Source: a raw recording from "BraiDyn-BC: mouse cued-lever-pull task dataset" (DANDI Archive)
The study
25 water-restricted, head-fixed mice were trained over 15 sessions to pull a lever with the right forelimb within 1 s of a tone and hold it for a water drop. Cortex-wide calcium and behaviour were recorded together.

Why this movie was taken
It samples training day 5 (31 of 42 trials rewarded) in awake female VG1-GC#122 (VGluT1-Cre::Ai162, 160 days old). GCaMP6s in excitatory neurons reports population activity, not single cells, through intact skull. Olfactory bulbs top, visual cortex bottom, left hemisphere left (could be mirrored). Left panel: blue-excited fluorescence, fixed contrast. Right panel: blue minus violet dF/F against each pixel's 25th percentile in this clip, -6.1% (black) to +35.8% (white); blood-flow signals may remain on vessels. 199 frames, 0-59.4 s, about 0.3 s each (9 raw frames averaged), blurring faster events. No scale. Tones (0.2 s): 3.9 s (missed), 33.7 s (successful pull); water 34.1 s. The lever was also pulled many times outside trials, often with licks; longest pull 34.0-39.9 s, licks 33.9-39.1 s. Load-sensor body movement is known only as 2 s means.

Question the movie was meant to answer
How does activity across the dorsal cortex vary over this minute, and does it relate to tones, pulls, licking, water or body movement?

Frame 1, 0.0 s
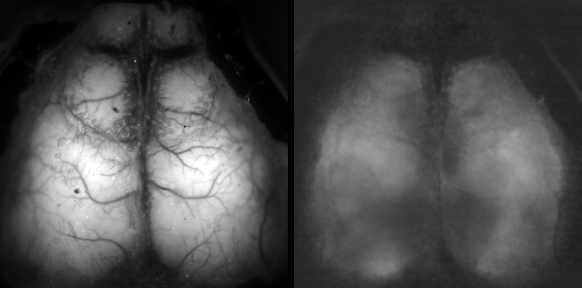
Excitatory neurons across both hemispheres of the dorsal cortex carry GCaMP6s, whose fluorescence rises when spiking and synaptic input let calcium into them. Each pixel sums many cell bodies and much neuropil, and the sensor's slow decay adds to the frame averaging, so this is regional activity rather than spikes. Motor areas lie in front, limb, trunk and whisker somatosensory areas in the middle to lateral cortex, retrosplenial cortex along the midline and visual areas behind. Callosal connections and shared thalamic and neuromodulatory input normally keep the two sides similar. Pial vessels and the midline sinus absorb light and stand out dark in the raw fluorescence. The experiment asks whether this activity follows tones, forelimb pulls, licking, water or general movement in a partly trained, thirsty mouse.

Now, before the first tone, the cortex is already moderately and unevenly active. Signal sits above its low reference level in frontal motor and central-to-lateral somatosensory cortex on both sides, with a strong patch at the back, probably in visual cortex, clearer on the left. Medial posterior cortex, probably including retrosplenial cortex, is quieter. No tone can explain this pattern; spontaneous activity or untimed movement could, and one frame cannot separate them.

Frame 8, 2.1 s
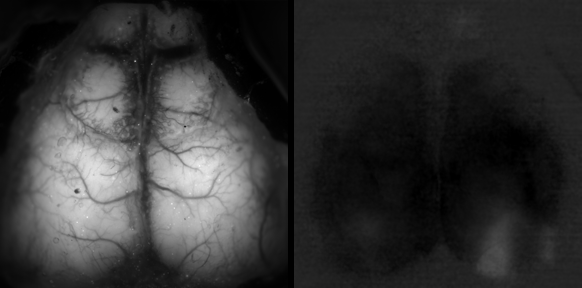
Excitatory activity collapses over most of the dorsal cortex within about two seconds, before any tone. Frontal motor cortex quiets first, central, probably limb, somatosensory cortex holds on past 0.6 s, and lateral somatosensory cortex, probably whisker or face areas, fades last, after 1.2 s. By 2.1 s most areas lie below their reference level, and the raw fluorescence has dimmed too. With GCaMP6s decaying slowly, so fast a fall suggests that firing dropped together on both sides, as when a movement bout or aroused state ends, though no behaviour here confirms that. Delayed blood-flow residue could deepen the dip.

Right posterior cortex escapes this: by 1.2 s a focal patch, probably visual, strengthens and then persists, weaker, with a smaller patch lateral to it. This could be linked visual areas sharing input or spontaneous activity; the left shows only a faint spot. Both olfactory bulbs also brighten briefly near 0.6 s, possibly with sniffing.

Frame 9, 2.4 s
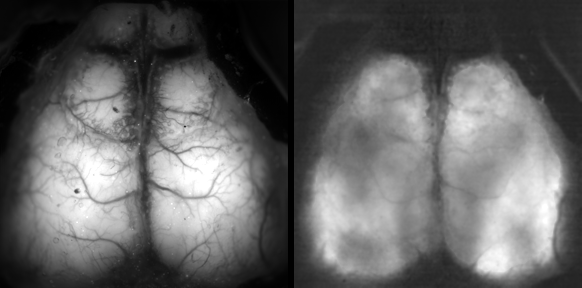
Excitatory neurons across nearly the whole dorsal cortex switch from quiet to strongly active within one 0.3 s frame, in both hemispheres. The raw fluorescence brightens too, and the step is too fast for a blood-flow response, so synchronous firing and synaptic input are the likely source.

The surge is uneven. Lateral and posterior cortex, probably whisker and visual areas, and medial frontal motor cortex rise most, while central somatosensory cortex rises less and a left lateral patch lags. The right visual-area patch that was already active is now among the strongest sites, but this frame averaging cannot show whether activity spread from it. The olfactory bulbs do not join in, so this is not a uniform change in illumination.

The tone is still 1.5 s away, so it cannot be the cause. Movement onset or arousal could recruit these areas together. Equally, silence followed by a global burst resembles a spontaneous down-to-up transition, which weakens my earlier suggestion that the dip was a movement bout ending.

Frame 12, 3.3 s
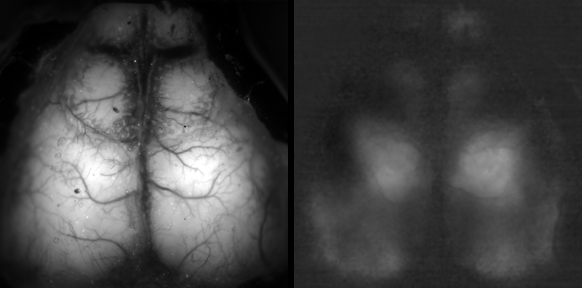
The cortex-wide burst ends almost as fast as it began, leaving excitatory activity concentrated in one matching area of each hemisphere. Frontal, lateral and posterior cortex fall steeply from 2.4 s and mostly reach or approach their low reference by 3.3 s, with weak residue in visual and medial frontal areas. Central cortex, probably the limb and trunk somatosensory areas, had joined the burst only modestly but then holds its level, so it stands out from 3.0 s. Since the same sensor decays quickly elsewhere, firing or synaptic input there probably continued.

The mirrored patches suggest shared input, perhaps sensory feedback from limb or postural movement combined with callosal coupling, but spontaneous activity lingering in these networks would look similar. Central cortex also outlasted frontal cortex during the first decline. The right olfactory bulb brightens separately, possibly with sniffing. All of this precedes the tone, and no behaviour timed here identifies a cause.

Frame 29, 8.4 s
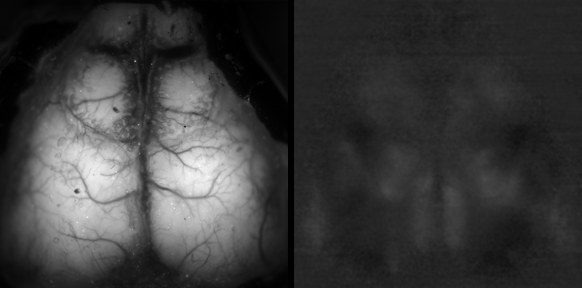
The cortex repeats its earlier cycle: near-global quiet, a widespread rise, then activity lingering in central somatosensory cortex. Excitatory activity falls well below reference almost everywhere by 4.2 s, just after the missed tone. The decline began before the tone, and medial frontal and left lateral cortex then rise only to about 5% near 4.8 s, so any tone response is small and late. A disengaged state might explain the miss, but one trial cannot show that.

Visual cortex activates almost alone by 5.7 s, mainly on the left, while somatosensory cortex is depressed. At 6.0 s, as a lever pull (5.8-6.3 s) and licks begin, signal rises across both hemispheres. The midline sinus brightens even more, because it absorbs less light, so blood volume there probably changes with the movement. Central cortex peaks near 6.6 s, just after the pull, and outlasts most other areas at 7.5 s. Limb or mouth feedback fits this central phase, although the earlier one had no recorded pull or lick. By 8.4 s only faint central activity and paired midline strips, probably retrosplenial, remain.

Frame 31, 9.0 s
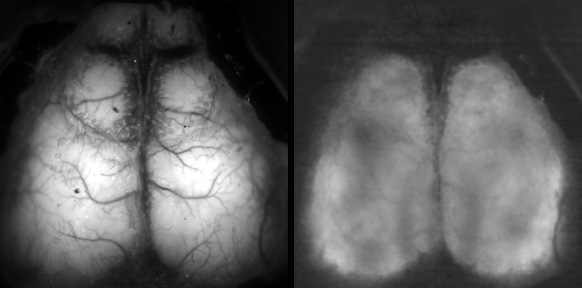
Excitatory neurons across both hemispheres fire up together for a third time. Near-quiet at 8.4 s becomes widespread activity by 8.7 s, and the signal still climbs at 9.0 s. The raw fluorescence brightens too, while the midline and large vessels stay darker than the tissue, so this surge looks more neuronal than the contaminated 6.0 s frame.

Lateral and posterior margins, probably whisker or auditory and visual cortex, rise most, with frontal motor cortex also strong. A paired anterolateral area, probably face or forelimb sensorimotor cortex, was already depressed at 8.4 s and lags, especially on the left, much as in the first burst. The olfactory bulbs again stay out.

Right visual cortex was quiet beforehand, so an active patch there is not a necessary precursor. No tone, pull or lick accompanies the burst, and body movement averages only 0.4 of its session mean around it. Arousal or irregular internal state changes therefore fit better than a sound response or vigorous movement, though small whisker or face movements would escape these sensors.

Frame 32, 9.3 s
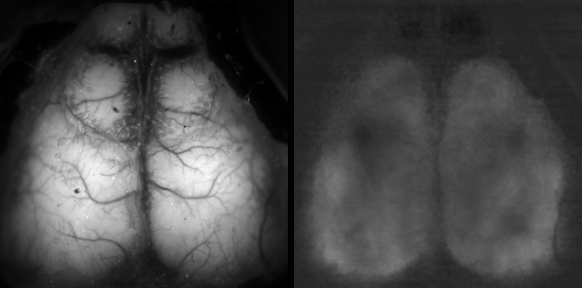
Excitatory activity drops across both hemispheres within one 0.3 s frame, ending the third burst sooner than the second. The remaining signal lies mainly in lateral and posterior cortex, probably whisker or auditory and visual areas, with some in frontal motor cortex. The anterolateral sensorimotor patches that lagged during the rise are again among the lowest, lower on the left, so they were probably recruited least throughout. Central somatosensory cortex has not outlasted its neighbours this time, so a lingering central phase is not an obligatory part of each cycle, though it could still appear later.

More than half of the frontal and lateral signal is lost in that frame, faster than GCaMP6s usually clears after firing stops, so trailing blood signal may be hastening the fall. The brain does not shift measurably in the image plane, and the raw fluorescence rises and falls with the burst, so the peak remains more plausibly neuronal. The olfactory bulbs dip too, for an unclear reason. No tone, pull or lick occurs here.

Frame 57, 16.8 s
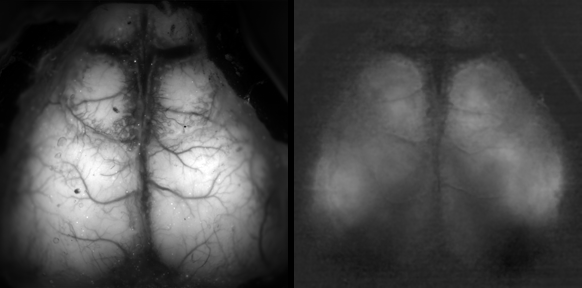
Excitatory activity now moves between distinct bilateral networks rather than simply switching on and off everywhere. By 10.5 s, at the end of a pull with licks (9.9-10.5 s), central somatosensory and anterolateral sensorimotor cortex are strongly active. Central activity stays high until about 12.9 s, through two more brief pulls and strong body movement, as the olfactory bulbs brighten. So the central phase did follow the third burst, and the anterolateral areas I called least recruited were recruited late.

Visual cortex dominates on both sides at 12.6-13.2 s, without a wider burst. Modest widespread signal at 14.4 s accompanies a pull and lick, with bright midline vessels that probably reflect blood volume, and near-global quiet follows at 15.6 s.

During a brief pull without licks (16.3-16.5 s), medial frontal and lateral cortex surge together to about 25% at 16.5 s while visual cortex stays low, nearly the reverse of 10.5 s; by 16.8 s they have already lost about half of that. In other mouse work whisker somatosensory cortex projects heavily to motor cortex [PMC11469677], so this is probably a whisker network active as the mouse moves, with the earlier pattern more limb- or face-related. No tone drives these shifts.

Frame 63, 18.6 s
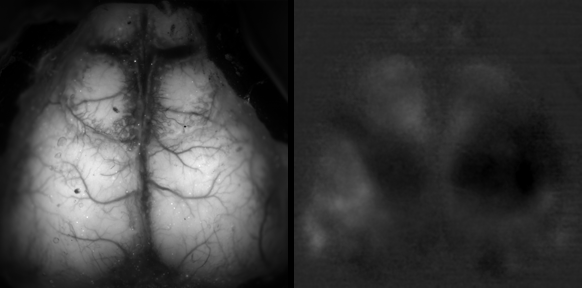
Excitatory activity passes through several networks and ends with the two hemispheres no longer matching. The widespread signal of 16.8 s collapses within about 0.6 s, sparing one focal spot in right somatosensory cortex that fades by 18.0 s and has no clear left partner, so local input or recurrent firing probably sustains it. Visual cortex, depressed on both sides at 17.1 s, becomes active bilaterally by 17.7 s, as somatosensory cortex sinks to its lowest level. Paired anterolateral frontal areas stay active into 18.3 s; in other mice this region is linked to licking and movement planning, but no lick occurs here.

By 18.6 s left lateral cortex, probably whisker or neighbouring areas, and left medial frontal cortex rise together, while right somatosensory cortex stays depressed. A right-forelimb pull starts at 18.8 s, within this frame's averaging, so the left-sided pairing could belong to its preparation or onset, or to one-sided whisker input, if the view is not mirrored. A purely global arousal signal cannot explain it. Delayed blood-flow residue could deepen the depressed areas.

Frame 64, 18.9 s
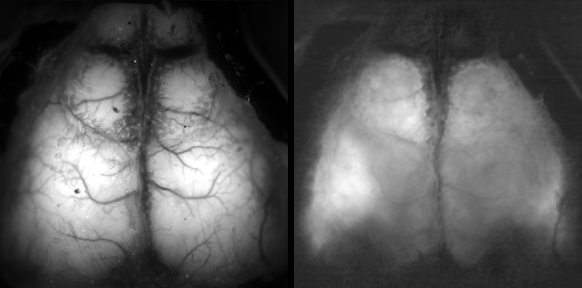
Excitatory neurons across frontal, somatosensory and retrosplenial cortex fire up together within one 0.3 s frame, but posterolateral visual cortex on both sides barely joins in. The surge is strongest in left lateral cortex, probably whisker somatosensory, and left medial frontal cortex, the pair already faintly active at 18.6 s. This suggests that the left whisker-motor network was engaged first and that wider excitation then added to it, though frame averaging cannot show spread. Right somatosensory cortex jumps from deeply depressed to moderate activity, with its lateral edge strongest, so its neurons were not locked out.

The raw fluorescence brightens too, the midline and large vessels stay darker than tissue, and the brain does not shift measurably in the image plane, favouring neuronal calcium.

Unlike the first and third bursts, this one spares visual cortex, so broad bursts do not recruit one fixed set of areas. It coincides with a brief right-forelimb pull without licks (18.8-19.0 s), so movement is a likely trigger, perhaps with one-sided whisker input or arousal acting on a lateralized state; no tone is near.

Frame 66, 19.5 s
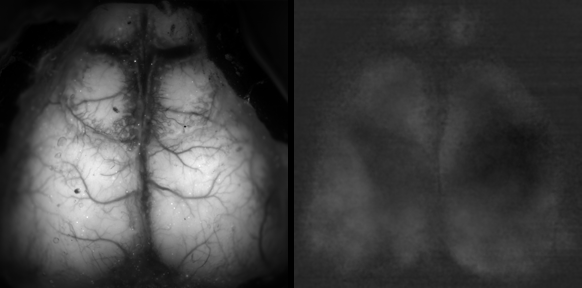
Excitatory activity falls across most of the dorsal cortex within 0.6 s, ending the fourth burst. The left lateral, probably whisker, and left medial frontal areas that led it are still the strongest at 19.2 s, and only a weak trace of them remains at 19.5 s. Visual cortex behaves differently: its neurons, barely engaged at the peak, gain a little signal at 19.2 s while the rest falls, and keep a faint level on both sides. This suggests weak, late recruitment rather than complete exclusion.

Right somatosensory cortex sinks back below reference, much as at 18.6 s, so the burst probably rode on a lateralized low state without resetting it. Reduced local drive could explain that, but slowly changing blood signal would also persist through the burst.

The olfactory bulbs, the right more clearly, brighten as cortex declines, as near 0.6, 3.3 and 11.7 s. Sniffing may accompany these declines, but breathing was not timed here.

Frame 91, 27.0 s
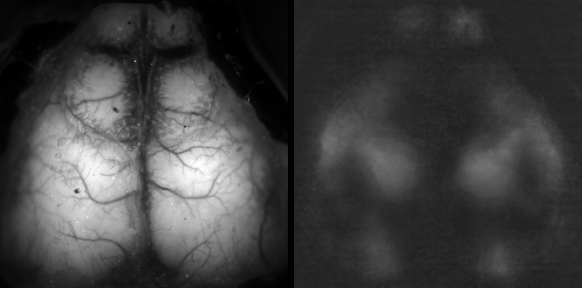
Excitatory neurons run through much the same sequence twice, about 5 s apart, each time with a pull and licks (licks 20.1-20.8 and 25.5-25.9 s), and with the hemispheres well matched again. At 20.7 and 25.8 s anterolateral sensorimotor and central somatosensory cortex are strongly active with visual cortex, while medial frontal and posterolateral, probably whisker, areas lag. At 21.9 and 27.0 s frontal activity has faded, but paired central patches persist after release, with a lateral, probably face, band. This is the 10.5 s network, which also accompanied a pull with licks, and right somatosensory cortex joins fully, so its earlier depression was temporary.

Between cycles, with no tone, pull or lick, visual cortex surges at 23.7 s to about 31% on the left and 21% on the right, with weaker medial frontal and lateral activity. Left visual cortex stays active at 24.6 s as central areas sink below reference; delayed blood-flow residue may deepen that dip. Midline vessels brighten around both lick bouts, probably a blood-volume effect.

The olfactory bulbs again brighten with and after the central phase. Limb and mouth movement with sniffing probably explains the repeated sequence; the visual surge needs another driver, perhaps arousal.

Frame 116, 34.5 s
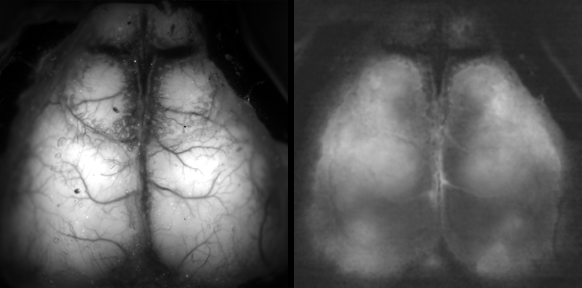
Excitatory neurons across frontal motor, anterolateral sensorimotor and central somatosensory cortex are strongly active at 34.5 s, 0.8 s after the tone and about half a second after the pull, first lick and water. Both hemispheres join, although the central signal is stronger on the left (about 21% against 17%), as expected for right-forelimb use if the view is not mirrored. Forelimb and mouth movement with sensory feedback probably contribute, but tone, action and reward are too close to separate. Bright midline vessels suggest that blood volume affects part of the signal.

A similar pattern occurred near 20.7 and 25.8 s without a tone but with pulls and licks, so it goes with action rather than sound. Another cycle came in between: after quiet at 28.2 s, broken only by a right lateral patch, medial frontal and lateral-posterior cortex rose by 29.1 s, before a pull with licks (from 29.4 s), and central cortex and the olfactory bulbs followed by 30.6 s. Medial frontal and lateral activity at 32.7-33.3 s preceded the tone, with no pull or lick and the lowest body movement of the minute, so the trial met ongoing internal activity.

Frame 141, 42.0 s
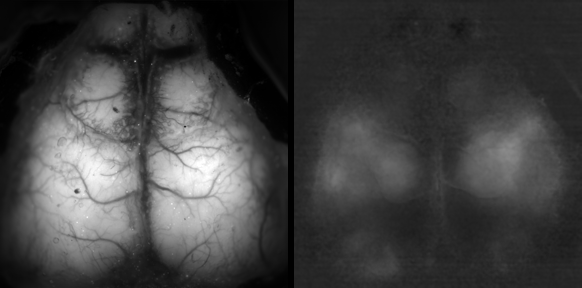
Central somatosensory cortex stays active on both sides through the long pull and licking, while the wider activation proves brief. Frontal motor and visual cortex fade to a few percent by 36.9 s, with licking and the pull still under way, and visual cortex sinks below reference at 38.4 s. Frontal neurons were therefore probably recruited most strongly at onset. The central patches, joined by an anterolateral band, fall to about half of their peak but persist to 39.6 s, far longer than one GCaMP6s decay, so limb, postural or mouth feedback probably keeps driving them. Body movement stays high throughout. The midline vessels dim faster than these patches, which favours a neuronal source.

The olfactory bulbs peak near 35.7 s, stay raised to 39.6 s and fall to or below reference by 42.0 s, roughly tracking the licking; sniffing could accompany it.

Central activity weakens but survives release at 40.8 s, then strengthens again by 41.7-42.0 s, more on the right, as the mouse makes a new short pull and lick (41.4-41.6 s). It therefore does not require a long pull or water, and its side does not simply follow the right forelimb.

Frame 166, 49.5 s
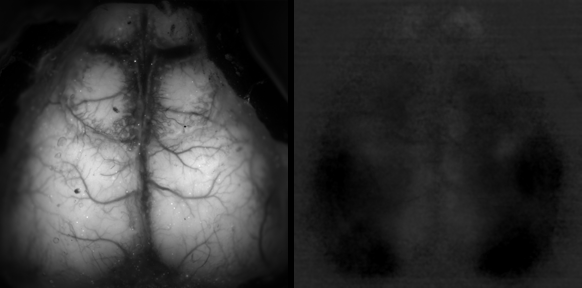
Excitatory neurons return to shorter cycles around brief pulls with licks (44.5 and 47.8 s), so the sequence needs neither a tone nor water. Central somatosensory activity shrinks to small patches by 43.2 s. Medial frontal, lateral and visual cortex are active at 44.4 s with central cortex near reference, then paired central patches and weaker visual activity remain at 45.6 s, after the pull.

The order repeats more strongly. Visual cortex surges nearly alone at 46.8 s, to about 23% on both sides; frontal, retrosplenial and lateral areas join at 47.1 s and reach about 24% in a broad burst at 47.4 s, before the pull begins. Central cortex peaks at 47.7-48.0 s, during the pull. This order suggests preparation or arousal first, then limb feedback. Visual activity at 47.1 s rings a dimmer core, perhaps higher visual areas around less active primary visual cortex. The midline is dark then but brightens by 47.4 s, so blood volume may add to that peak.

By 49.5 s nearly all cortex is quiet. Lateral and posterior areas dip deepest; the delay fits leftover blood-flow signal following their activity, besides reduced firing.

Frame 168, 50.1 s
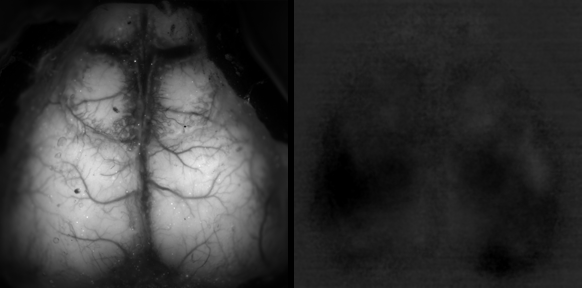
Excitatory neurons stay largely quiet across the cortex, but areas leave the trough at different times. Visual cortex, deeply depressed on both sides at 49.5 s, partly recovers by 49.8 s, leaving only a small low patch on the right by 50.1 s. Retrosplenial and neighbouring medial posterior cortex rises slightly at 49.8 s, then fades. The olfactory bulbs also lose their faint signal.

By 50.1 s right lateral cortex, probably whisker somatosensory, climbs from deeply depressed to about reference within one frame, while its left partner stays low. So fast and one-sided a rise suggests renewed local firing, perhaps from one-sided whisker input or spontaneous activity, rather than blood clearing alone; it resembles, with sides reversed, the asymmetry at 18.6 s. A right-forelimb pull starts at 50.3 s, at the end of this frame's averaging, so preparation or movement onset could also contribute.

Central somatosensory cortex is now among the lowest areas, about 2 s after its own peak. Lateral and visual areas dipped at a similar delay, so reduced firing plus trailing blood-flow residue remains plausible. No tone occurs here.

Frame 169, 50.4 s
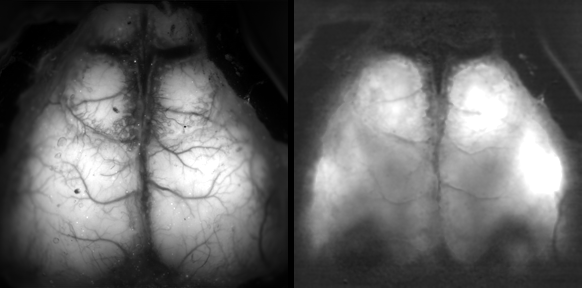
Excitatory neurons fire up together across frontal motor, lateral and, less strongly, central somatosensory and retrosplenial cortex within one 0.3 s frame. The surge is strongest in right lateral cortex, probably whisker somatosensory, which had begun to recover at 50.1 s, and in right frontal motor cortex, which showed only a trace then; both exceed the displayed range. Left lateral cortex, still deeply depressed at 50.1 s, joins more weakly. This supports renewed firing as the cause of the earlier right-sided rise.

The pattern resembles the 18.9 s burst with the sides reversed: a lateral-frontal pair leads, the other hemisphere follows through callosal or shared input, and posterolateral visual cortex stays low on both sides. This burst too coincides with a brief pull without licks (50.3-50.6 s). Both pulls use the right forelimb, so the leading side is not set by the pulling limb; one-sided whisking or touch, or arousal acting on an uneven state, could set it. No tone is near.

The raw fluorescence brightens while the midline and large vessels stay darker than the tissue and the olfactory bulbs stay low, favouring neuronal calcium.

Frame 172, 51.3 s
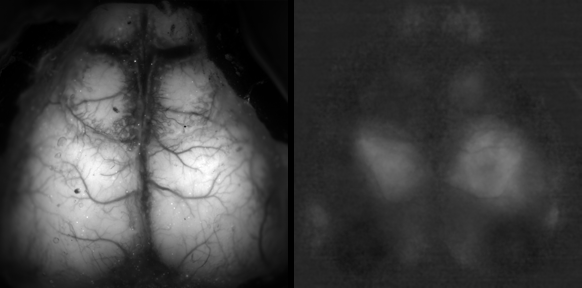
The burst led by the right lateral and frontal areas gives way to paired central somatosensory activity within 0.9 s. Frontal motor and lateral, probably whisker, cortex lose most of their signal by 51.0 s and are near reference at 51.3 s apart from faint traces. Central neurons fall much less, from about 20% to 11%, so firing or synaptic input there probably continued. The pull ends at 50.6 s, so limb or postural feedback could sustain it.

The strong right lateral bias largely disappears: central cortex is active on both sides, somewhat more broadly on the right. At 18.9-19.5 s, by contrast, a lateralized burst ended with right somatosensory cortex depressed, so one-sided onset does not prevent a bilateral central phase. The right patch keeps a dimmer core, already present during the burst, which could be a less recruited body-map region or leftover blood signal.

Visual cortex stays low until 51.0 s, then moves back toward reference. The olfactory bulbs brighten again as frontal cortex quiets, perhaps with sniffing. No tone or lick occurs here.

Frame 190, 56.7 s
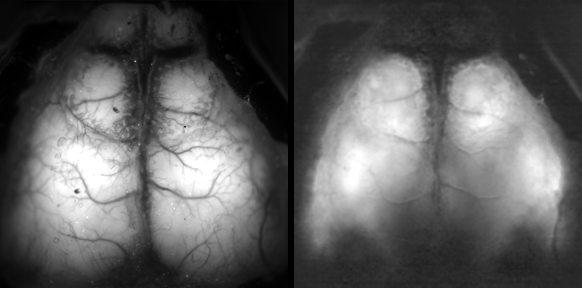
Excitatory activity alternates between visual and frontal-somatosensory networks, with two of the clip's strongest bursts. By 52.2 s both visual cortices are strongly active, without a pull or lick, with weaker paired medial frontal strips, while somatosensory cortex falls below reference. Visual cortex is itself depressed by 53.1 s and stays low as frontal and lateral cortex surge at 53.4-53.7 s, during a pull with a lick (53.4-54.2 s). Left lateral cortex, probably whisker, reaches about 32% against 18% on the right, and central cortex joins, also more on the left. Most of this is lost by 54.3 s, and at 54.9 s only faint central patches remain as the olfactory bulbs brighten, so even a strong burst may leave little lasting central activity.

Visual neurons return modestly at 55.8 s over deeply depressed somatosensory cortex, then frontal and lateral areas surge on both sides by 56.7 s, around a brief pull at 56.5 s, with visual cortex spared. Visual sparing here follows recent visual activity, suggesting reduced excitability or leftover blood signal. The dark midline and brighter raw fluorescence favour neuronal calcium. No tone or water is near; movement, with whisking or arousal, probably drives both bursts.

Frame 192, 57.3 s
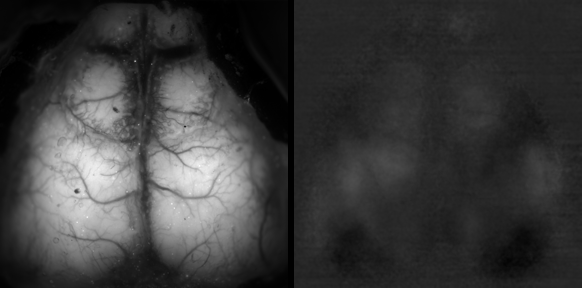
Excitatory activity collapses across frontal, lateral and central cortex within 0.6 s, with the raw fluorescence dimming too, so one of the clip's strongest bursts is also brief, like the short pull at 56.5 s that accompanied it. Most areas are near or below reference by 57.3 s. The fall outpaces usual GCaMP6s decay, so trailing blood signal may be hastening it; the brain does not shift measurably in the image plane, which argues against brain movement as the source of the peak.

Weak activity lingers in left central and both lateral areas, probably limb and whisker somatosensory cortex, with a trace in right frontal cortex. Right central cortex, already weaker during the burst, keeps almost none. The central phase is therefore faint and one-sided here, so a strong burst does not guarantee a bilateral one, at least this soon.

Visual cortex sinks well below reference on both sides, about 1.5 s after its own modest activity. Reduced firing or delayed blood-flow signal could explain this; scattered light from active neighbours may have partly hidden the dip at 56.7 s. The right olfactory bulb brightens faintly. No tone or water occurs here.

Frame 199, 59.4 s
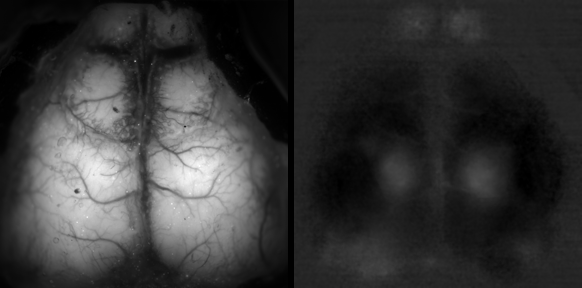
Central somatosensory cortex becomes active on both sides with a new pull and licks (57.7-58.2 s), so this phase goes with fresh movement rather than with the burst before it. After a trough at 57.6 s, deepest in anterolateral cortex, a left central patch strengthens at 57.9 s and the right joins by 58.2 s, along with lateral, frontal and left visual areas. The wider signal then fades. The left patch leads, with an anterolateral extension at 58.8 s, as expected for a right-forelimb pull if the view is not mirrored, but by 59.4 s the right is slightly stronger. This shifting balance suggests partly independent drive to each side, perhaps limb or postural feedback.

Surrounding frontal and lateral cortex sinks well below reference, through reduced firing or trailing blood signal. Midline vessels brighten from 57.9 s, so blood volume contributes, but cannot easily explain the compact patches. The olfactory bulbs brighten again, perhaps with sniffing.

Across the minute, this central phase recurs without tone or water, lasts longest during the long pull and licking, and rises and falls with mean body movement. That favours movement feedback over sound, but one rewarded trial cannot prove it.

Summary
Excitatory neurons in the dorsal cortex work as linked regional networks, usually matched across hemispheres through callosal and shared subcortical input. GCaMP6s shows these networks alternating between quiet troughs, broad bursts and smaller regional patterns. Near-global bursts came at 2.4 and 9.0 s without any pull or lick, and a broad one at 47.4 s just before a pull. Bursts in frontal and lateral cortex that largely spared visual cortex (16.5, 18.9, 50.4, 53.7 and 56.7 s) each came with a short pull. Central, probably limb and trunk, somatosensory cortex was typically active during and after pulls (6.6, 10.5, 20.7, 26.1, 30.0, 47.7 and 58.5 s). Its longest activation ran through the long pull and licking, from about 34.2 s to just after release. Visual cortex also surged without pulls (12.9, 23.7, 46.8 and 52.2 s). Left lateral cortex led at 18.6-19.2 and 53.4-54.0 s, right at 50.1-50.7 s. Brief brightening of the midline vessels, mostly with licks, probably reflects blood volume; trailing blood signal may deepen some troughs.

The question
Activity varies by region within a few tenths of a second, and part of it relates to movement. Across 2 s means, central activity rises and falls with body movement (rank correlation 0.79), as it does in two later sessions of this mouse (0.40 and 0.86), whereas frontal and lateral bursts do not follow it here (about -0.2). Central, anterolateral, frontal and lateral signals rise at pull onsets more than chance timing predicts; visual cortex does not clearly do so. Licks mostly accompany pulls, so the two cannot be separated. Tones are not needed: the missed tone at 3.9 s fell in a decline, with at most a small late response. Activation at 34.5 s followed tone, pull, lick and water too closely to separate, but resembled untoned pulls with licks at 20.7 and 25.8 s. One rewarded trial shows association, not cause, and water alone cannot be tested.

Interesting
First, frontal, lateral or visual activity sometimes precedes a pull (29.1 and 46.8-47.4 s). In other mice, cortical activity predicts self-initiated pulls seconds ahead [PMC9671502]. Preparation or arousal could explain it, but similar activity at 2.4 and 32.7-33.3 s led to no immediate pull. Brief large bursts also occur as abnormal discharges in some GCaMP6 lines [PMC5604087]; the link to pulls makes this less likely, and field-potential recording would test it.

Second, the olfactory bulbs brighten about 0.3 s after central cortex and track body movement, in this and two later sessions. Sniffing during movement could explain it. Recording respiration and blocking nasal airflow would test it.

Third, lateral and medial frontal cortex led together on either side although every pull used the right forelimb. This could be a lateralized whisker-motor network; filming both whisker pads and trimming one side would help. Visual cortex was low in these bursts, sometimes after its own activity (52.2-53.7 s) but also without it (18.9 and 50.4 s), so competition between networks, not only reduced excitability or trailing blood signal, is possible. I have low confidence in any one.

